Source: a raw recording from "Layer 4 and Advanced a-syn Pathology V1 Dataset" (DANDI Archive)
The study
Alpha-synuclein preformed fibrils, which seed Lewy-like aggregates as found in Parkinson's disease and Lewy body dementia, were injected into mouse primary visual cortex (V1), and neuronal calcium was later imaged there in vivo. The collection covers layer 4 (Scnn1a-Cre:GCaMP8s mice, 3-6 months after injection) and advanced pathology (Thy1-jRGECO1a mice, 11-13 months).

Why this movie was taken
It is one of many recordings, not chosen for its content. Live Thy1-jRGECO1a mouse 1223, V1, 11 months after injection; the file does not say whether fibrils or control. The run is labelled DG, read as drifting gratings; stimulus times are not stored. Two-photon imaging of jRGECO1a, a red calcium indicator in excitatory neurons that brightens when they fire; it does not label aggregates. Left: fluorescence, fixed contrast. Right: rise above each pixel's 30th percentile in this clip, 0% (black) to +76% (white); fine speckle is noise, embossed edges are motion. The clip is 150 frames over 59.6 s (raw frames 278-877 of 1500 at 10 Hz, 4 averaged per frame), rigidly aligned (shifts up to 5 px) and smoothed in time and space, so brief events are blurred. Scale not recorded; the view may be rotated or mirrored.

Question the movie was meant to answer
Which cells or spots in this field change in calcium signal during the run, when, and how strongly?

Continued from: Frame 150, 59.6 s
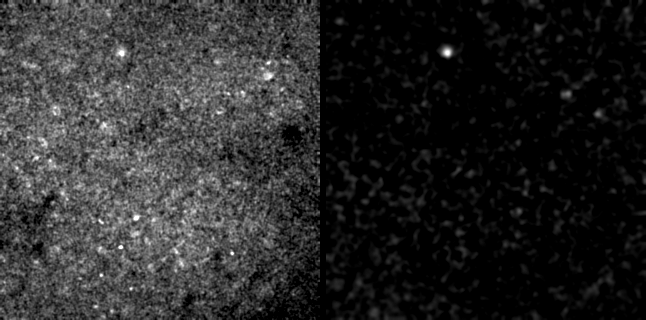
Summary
In this patch of V1, jRGECO1a brightens when excitatory neurons fire and calcium enters, then dims as pumps and buffers clear it. Two kinds of activity run together. The neuropil swells across the whole field about every four seconds, from 1.2 s to 56.8 s, probably a shared response to each grating. On top of it, compact sites fire sparsely, usually a few in turn and not always in step. A lower-left spot rose strongly at 5.6 s and became the most persistent responder. Scattered sites took turns until about 22 s, a quieter stretch followed until 28 s, then bursts became more vigorous. Many sites rose together at 36.8–37.2 s with one of the two largest swells; by 38.0 s a lower-middle site dominated. The lower-left spot stayed at the display limit from 39.2 to 42.0 s, probably through repeated spiking. Brief bursts followed, then a co-active group at 54.0–57.2 s, when the tissue also moved and some structures may have shifted into view. The field was nearly silent at 58.4 s, before one upper-left site rose strongly by 59.6 s.

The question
The movie answers this partly. It clearly shows which sites rise and roughly when: the lower-left spot (5.6, 10.8, 20.0–20.8, 34.0–34.8, 37.2, 39.2–42.0, 44.8–45.6, 49.2–53.2 s), lower-right cells (30.8, 31.6, 36.0–36.8, 48.8 s), the upper-right cluster (21.2, 32.4, 36.8–37.2 s), two lower-middle sites (37.2–38.0 s; 37.2, 39.2–40.0 and 53.6–57.2 s), one upper-left site (17.2, 37.2, 49.2 s) and another (38.8, 54.4–57.2, 59.6 s). The neuropil usually rises about 10% per swell, up to nearly 30% at 37.2 s and similarly at 56.8 s. Strong peaks reach the +76% display limit, so larger ones are clipped; many others are much weaker. Averaging and smoothing blur onsets and lower brief peaks. Focus looks stable for most of the clip, but movement makes 54–57.6 s less certain. Soma identity, grating tuning and any synuclein effect remain unresolved.

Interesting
1. The lower-left spot is clearly raised for about 24 s of the minute in some 11 episodes, well ahead of the next site at about 15 s. It could be an unusually active neuron, one well driven by the stimulus, or a hyperexcitable one. Its firing does not repeat every four seconds. Repeated activity is fairly certain, its cause unknown. Recordings in darkness, tuning tests and post-mortem aggregate staining of the same cell would help.

2. Several tiny points stay bright throughout yet never rise more than about 20%, less than the largest neuropil swells. They could be indicator in lysosomes, which is documented for jRGECO1a in mouse V1 (PMC4846379, PMC6181368), autofluorescent lipofuscin in an aged brain, or boutons. That they differ from firing sites is fairly sure, their identity a guess. Lysosomal staining, spectral imaging and uninjected controls could separate these.

3. The diffuse swells keep a four-second rhythm through the clip, differing mainly in size. The same period is strong in gratings runs from two other mice in this dataset, weaker in a second gratings run of this mouse, and absent in its spontaneous run. This suggests a stimulus cycle with visually driven neuropil, which in mouse V1 is more reliable than single cells (PMC5519560). Confidence in the rhythm is high and in the gratings as its cause moderate to high. The varying size, and a rise in proportion to local brightness, argue against stray screen light; running or arousal may explain the largest swells. Stimulus logs and pupil and running records would test it.

